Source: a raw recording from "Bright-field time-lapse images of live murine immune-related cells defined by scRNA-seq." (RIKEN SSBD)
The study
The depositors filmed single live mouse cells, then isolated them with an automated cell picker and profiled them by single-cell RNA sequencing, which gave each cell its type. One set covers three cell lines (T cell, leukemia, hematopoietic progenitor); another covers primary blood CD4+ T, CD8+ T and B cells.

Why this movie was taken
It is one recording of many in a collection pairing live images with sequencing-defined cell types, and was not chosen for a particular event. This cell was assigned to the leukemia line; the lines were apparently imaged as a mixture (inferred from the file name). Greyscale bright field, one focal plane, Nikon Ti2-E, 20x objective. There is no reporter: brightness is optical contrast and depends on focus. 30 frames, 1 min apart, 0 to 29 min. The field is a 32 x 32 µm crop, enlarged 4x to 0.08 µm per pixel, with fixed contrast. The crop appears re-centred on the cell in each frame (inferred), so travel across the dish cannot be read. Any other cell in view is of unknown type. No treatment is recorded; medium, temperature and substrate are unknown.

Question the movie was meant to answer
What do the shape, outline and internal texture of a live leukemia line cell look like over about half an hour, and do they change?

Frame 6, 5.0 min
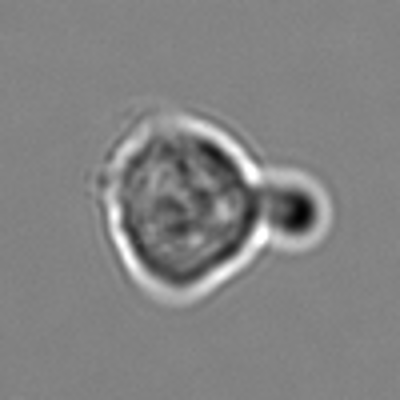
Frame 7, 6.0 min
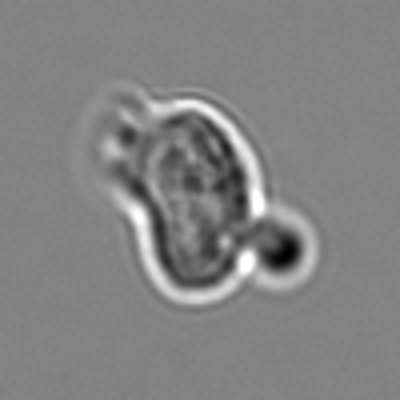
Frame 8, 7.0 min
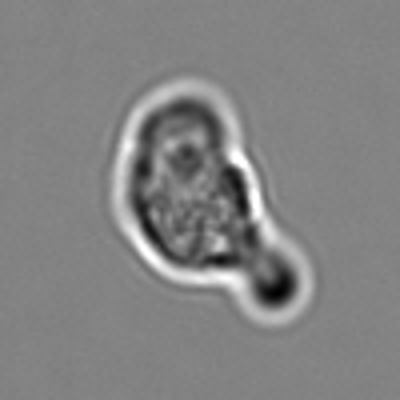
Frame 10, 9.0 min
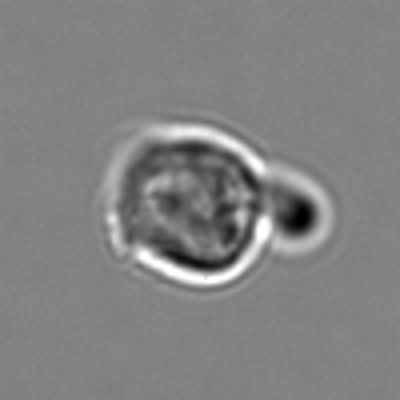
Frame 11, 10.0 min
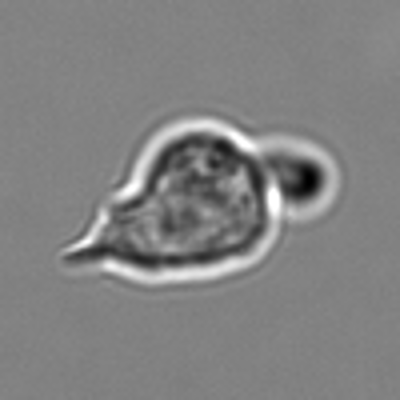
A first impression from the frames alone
The front may turn first and the knob swing after it to restore opposition, as if the tail followed the steering. By rough eye estimates of angle, several off-axis fronts are followed by the knob moving toward the side opposite them. Fronts at 4-5 min lean away and the knob swings by about 45 degrees at 6-7 min. The fronts at 21-22 min sit well off axis and the knob advances about 30 degrees by 23 min. The flank veil at 28 min is followed by a knob shift of about 35 degrees at 29 min. The side lobe at 15 min also points nearly the same way in the field as the front at 21-22 min, as if it were an early attempt at a turn completed later. The notes treat the coupling as loose polarity and do not test its order in time. Exceptions exist (small or opposite knob moves after 7, 15 and 26 min), so this is a hypothesis. In other leukocytes a front can steer while the uropod follows.

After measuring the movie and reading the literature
Tail swings do not measurably trail the front
In one crawling leukemia cell the tail-like knob stays roughly opposite the front, but of 12 clearly off-axis fronts only 7 were followed by a knob move to the matching side, about what chance and steady drift would give (5.9).

The cell carries a small dark knob on one side and makes ruffles, spikes or lobes on the far side. The claim is that the front turns first and the knob then swings round to face away from it, as a tail follows steering. What cannot be tested here is travel across the dish, order within a minute, and cause: the crop is re-centred, frames are a minute apart and nothing is labelled.

I measured knob and front direction in all 30 frames of this one cell. The front was found by outline protrusion, by loss of the bright halo, and by eye on shuffled frames with the knob masked. All three quoted swings are real: 42 degrees over 5-7 min, 30 degrees from 21 to 22 min and 35 degrees at the last step, each after an off-axis front. Knob and front stay opposed, usually within 18-26 degrees, while the knob passes through about 200 degrees.

The order in time is not supported. Front offset does not predict the next minute's knob move (r = 0.01, -0.18, 0.15), nor does the consensus of the three measures (r = -0.01). By eye, 7 of 12 fronts at least 30 degrees off axis were followed to the matching side, where chance with the knob's drift gives 5.9; the automated measures give 3 of 8 and 4 of 11. The largest offset, 76 degrees at 15 min, was followed by 1 degree. Without the three quoted events the by-eye correlation is -0.14.

Some results lean the other way. One sign test among many gives 12 of 16 (p = 0.04), but its correlation is 0.06 and the other measures disagree. Power is modest: with 10 degrees of front error, following at 30% of the gap per minute would be caught in 86% of simulations and 20% in 56%; with 20 degrees of error, 54% and 29%. Weak or sub-minute following remains possible. Front and knob turn together within a minute (r 0.39-0.54), but no more than the shared-axis null allows. Knob-first lags are slightly larger (0.24-0.33) and also not significant.

One of five opened movies, another leukemia cell, has a lasting tail; rough hand marks there show no lagged effect (r = 0.16, p = 0.48). The other four cannot be tested.

The record reports nothing on this, and no paper was found. A front that leads and a rear that follows is known in neutrophils (PMC8595366), so even a positive result would be a new case of a known kind. Best reading: a short-lived front scattering around the pole opposite a lasting, inferred uropod, with no measurable leader.

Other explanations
1. Front steers, knob follows within less than a minute (about 15%). For: known order in turning neutrophils; same-minute turning. Against: not resolvable here; same-minute r does not exceed the null; the +76 deg front at 15 min was not followed.
2. Front-led following at 1-2 min, as proposed (about 8%). For: three quoted events; 7 of 12 by eye; one isolated sign test (12/16, p=0.04). Against: r near zero throughout; 7 of 12 is chance with drift; 3 of 8 and 4 of 11 with the automated fronts. Weak following not excluded.
3. Knob leads and the front is remade opposite it (about 7%). For: front change one frame after knob change r 0.24-0.33, larger than the reverse lag in all three measures; -offset against next front change r 0.52-0.69. Against: the first is not significant (p 0.10-0.22); the second is at or below the 0.66-0.67 that memoryless offsets give by arithmetic.
4. Whole-cell rotation or out-of-plane knob waving (can coexist). For: knob blurred and dark, its look changes in frame 18. Against: front-to-knob angle changes each minute; no fixed marker to test it.
5. Centring or cropping artefact. Against, for the swings: other centres change knob angle by 1.5-1.8 deg on average, far below 30-45 deg.

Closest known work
Nearest: PMC8595366 (opened, matched passages): HL-60 neutrophils, 'a front that leads and a rear that follows'; polarised neutrophils steer the front into a U-turn. Same: the proposed order. Differs: stimulated cells, reversals in channels. What is left as new here: nothing shown.
PMC10553818 (opened, matched passages): stimulated HL-60 cells turn continuously or by U-turn with an insensitive back. Differs: light-driven; no knob angle in the passages read.
PMC9225946 (opened, matched passages): zebrafish neutrophils, temporal cross-correlation of front actin with turning. Differs: in vivo gradients, no uropod angle in the passages read.
PMC7010256 (opened, matched passages): human CLL cells with leading edge and uropod. Differs: no turning order in the passages read.
PMC5614560 and PMC2920832: search openings only; neutrophil protrusions and direction changes; ordered pseudopods in Dictyostelium.

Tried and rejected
The darkest-point knob detector failed in frame 18 and was replaced there by eye. The first power simulation assumed error-free fronts and was too generous (95% at 30% gain); it is replaced by a check. The 'knob leads' offset correlation was rejected after shuffling. Angle jitter in the knob would push the front-leads correlation up, not down, so it cannot hide the effect by that route; the jitter simulation output was truncated and is not used. Raw data: inscribed-circle and crop re-centring remove travel and the 1-min excerpting hides fast order; either could conceal a lag. No frames were averaged or repeated (smallest frame difference 7.3 grey levels). Single-plane projection could hide knob tilt.

